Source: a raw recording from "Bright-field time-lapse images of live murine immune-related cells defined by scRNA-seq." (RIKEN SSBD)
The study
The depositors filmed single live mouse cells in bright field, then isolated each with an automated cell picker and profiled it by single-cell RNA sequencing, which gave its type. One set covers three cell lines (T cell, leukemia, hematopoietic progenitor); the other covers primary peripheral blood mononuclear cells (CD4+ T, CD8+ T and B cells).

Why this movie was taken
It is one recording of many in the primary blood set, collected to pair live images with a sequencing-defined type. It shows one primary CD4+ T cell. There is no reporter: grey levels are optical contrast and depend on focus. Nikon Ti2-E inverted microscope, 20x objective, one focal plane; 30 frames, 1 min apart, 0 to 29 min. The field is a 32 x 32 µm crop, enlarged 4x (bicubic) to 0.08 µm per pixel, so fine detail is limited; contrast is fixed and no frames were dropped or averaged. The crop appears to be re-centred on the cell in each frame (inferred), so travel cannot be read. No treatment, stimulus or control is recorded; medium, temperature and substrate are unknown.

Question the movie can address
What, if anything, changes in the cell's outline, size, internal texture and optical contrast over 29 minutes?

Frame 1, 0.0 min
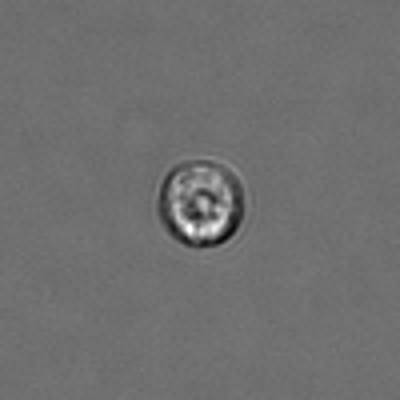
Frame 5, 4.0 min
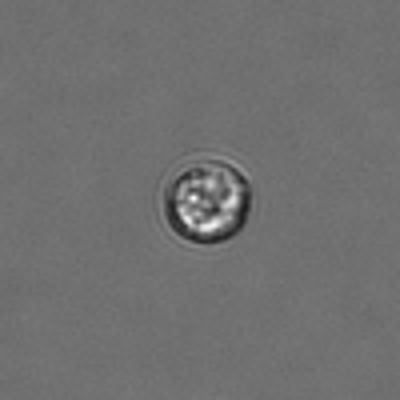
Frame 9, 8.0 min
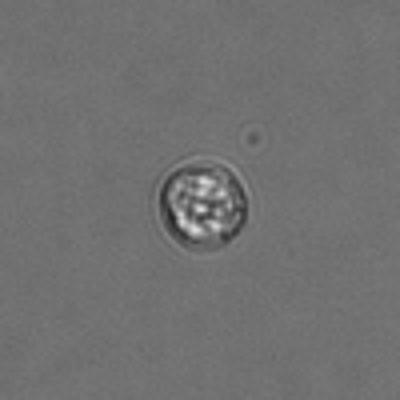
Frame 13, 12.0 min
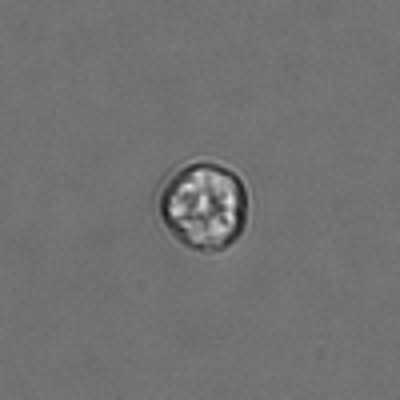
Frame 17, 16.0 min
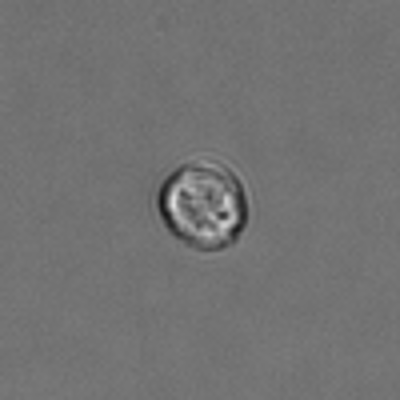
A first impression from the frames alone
Thermal tumbling alone may be fast enough to reshuffle this cell's interior every minute. Frames show: interior texture is as unlike after 1 min as after 10 min, and the long axis turns about 20° per minute at 22-24 min and about 55° at 24-25 min. Established physics: for a free 7 µm sphere in water-like medium near room temperature, rotational diffusion gives roughly 40° rms per axis per minute, somewhat less near a floor. Inference: the axis swings and texture loss have about the size expected of an unattached cell turning by Brownian motion, with no need for rolling or organelle traffic. This gives the tumbling alternative a rate. It also predicts that dents and corners on a rigid body should often reappear displaced by tens of degrees; those that appear and vanish in place would be candidates for active cortex. Medium viscosity, temperature and attachment are unknown.

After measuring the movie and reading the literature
Heat tumbling alone doubtful for changing T cell
The fine pattern inside this blood T cell is unrecognisable one minute later, and while random heat-driven turning is fast enough to do this, a simple simulation says it should have left a faint trace that was not found, so the cause stays open.

A resting T cell that has not stuck to its dish can turn freely, so one frame a minute may show a different face each time. The first reader proposed that heat alone turns this cell fast enough to explain its changing interior. The deciding controls, fixed cells, beads or imaging every 1-2 s, do not exist here, and no turning was tracked directly.

What is seen: in 29 of 29 frame pairs taken together, interior texture is nearly uncorrelated after one minute, 0.13 at lag 1 against 0.08 at lag 10, and -0.02 for fine texture. Noise cannot do this. Allowing for centring error and in-plane rotation gives 0.427 against null 0.420. The long-axis evidence is weak: the cell is nearly round and only 2 of 29 steps are reliable. The 24-25 min swing is seen by two methods; the 20° per minute before it is not.

The rate arithmetic is right: 35-41° rms per axis per minute at 25 °C, and simulated rigid bodies lose registered texture from about 28°. Heat is sufficient for the loss. It is unlikely to be the only cause: simulated rigid thermal turning leaves an excess match of 0.07-0.12 under in-plane rotation, while the main movie shows 0.007±0.010 and all six movies 0.001-0.019. That all six are positive hints at a small remnant. The optical model is simple and uncalibrated, so this is an inference, not a proof.

The cell moves 5.9 µm/min in the camera frame with straightness 0.98; 3 of 6 cells move faster than 5 µm/min. The background used for this is fixed to the camera, so stage or dish drift is not excluded, though p6_1 on the same plate is nearly still late on. Rolling with drift could add up to 88° per minute without slip. A roll of 88° would match the data, but the more realistic 45° would leave 0.049, and no roll along the travel direction was found. 'No need for rolling' is therefore untested rather than wrong.

Fine texture is lost in 5 of 5 other movies, T and B cells alike, including p6_1 while it moves only 0.82 µm rms per minute. Loss within a minute is thus not diagnostic of tumbling. Against an internal cause, tilt in place and focus change remain possible, and one movie's contours (p5_31, p=0.02) do persist.

Judgement: an unresolved mixture, 60%; rigid thermal tumbling alone, 20%. No source paper was found. The nearest paper opened spins suspended T cells by flow (PMC11536124). What remains is methodological: one-minute frames cannot read organelle motion or orientation in these six cells.

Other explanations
1) Rigid thermal tumbling alone (about 20%). FOR: rate sufficient. AGAINST: missing remnant. Sideways jitter gives D at most 0.0084 µm²/s, 13% of free, so mobility is hindered, though in-plane spin is less hindered near a wall than sliding (established).
2) Passive rolling with drift as the main cause (about 10%). FOR: 5.9 µm/min in the camera frame would be 88°/min without slip; simulated 88° roll leaves 0.004±0.007, matching the data. AGAINST: wall hydrodynamics gives about half that (established, inferred here), and 45° roll leaves 0.049±0.008, more than seen; no peak along the travel direction; retention does not fall with speed in any movie (main Spearman -0.17, p=0.38); slow cells lose texture too. The background is camera-fixed, so stage or dish drift is not excluded: p6_1 on the same plate is nearly still late on and steps of the plate 6 movies show no shared jitter with the main movie, but simultaneity is unknown.
3) Internal or cortical change alone (about 10%; likely contributor). FOR: slow cells lose fine texture; p6_1 reliable axis steps are small (rms 20°, n=9); dents do not reappear rotated in the main movie. AGAINST: tilt in place not excluded; p5_31 contours do match better at lag 1 than lag 10 (0.73 against 0.65, p=0.02, 1 of 6 movies, uncorrected).
4) Focus change: contrast varies frame to frame; contributor, not separable. Noise and centring: excluded or handled.

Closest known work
Nearest opened: PMC11536124 (passages). It says drift of suspended cells precludes systematic 3D imaging unless cells are fixed, attached or imaged fast, and spins single K562 and naive or activated T cells by flow shear. Same: free lymphocytes move and can be turned by shear. Different: deliberate fast spinning in droplets; no thermal rate and no texture decorrelation in the passages read. PMC12521481 (passages): commentary on tomography of leukemia cells rotating in flow; microfluidic, not a still dish. PMC9806822 (search opening only): Brownian motion or motility of bacteria causes artefacts in 3D phase imaging. PMC11520405 (search opening only): immune-cell movement above 10 µm/min leaves label-free frames out of focus. Left as new: only a rate comparison and a measured lower bound on texture loss for these movies; the physics is standard.

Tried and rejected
My first draft made drift-driven rolling the leading cause; the larger simulation and the camera-fixed background count against that, so it was lowered. Measurements against the final reading: excess match slightly positive in 6 of 6 movies; coarse in-plane match above lag 10 in p6_1 (p=0.013) and p5_31 (p=0.002), near 0.05 in p6_46 and p1_23, not significant for fine texture with shift search; within ±60° p6_46 0.335 against 0.267 and p5_31 0.300 against 0.223; p5_31 contour p=0.02. Main movie lag 2 match (0.438) exceeds lag 1 (0.427), which argues for noise. Raw texture correlation is contaminated by fixed rim asymmetry (p6_46 keeps 0.35 at lag 20). Tilt-axis search: main 0.388 at lag 1, 0.399 at lag 10. Spot prediction failed between frames 6 and 7 and at 13. One x-step correlation between main and p5_31 (r=0.47, p=0.01) and one y-step correlation between p6_46 and p6_1 (r=-0.48, p=0.01) appeared among 30 tests, not interpreted. Raw data: bicubic enlargement from 0.32 µm pixels limits detail; some pixels clip at 0 or 255; re-centring hides travel but cannot rotate texture; no averaging or dropped frames. One-minute sampling is what makes the cause unreadable.

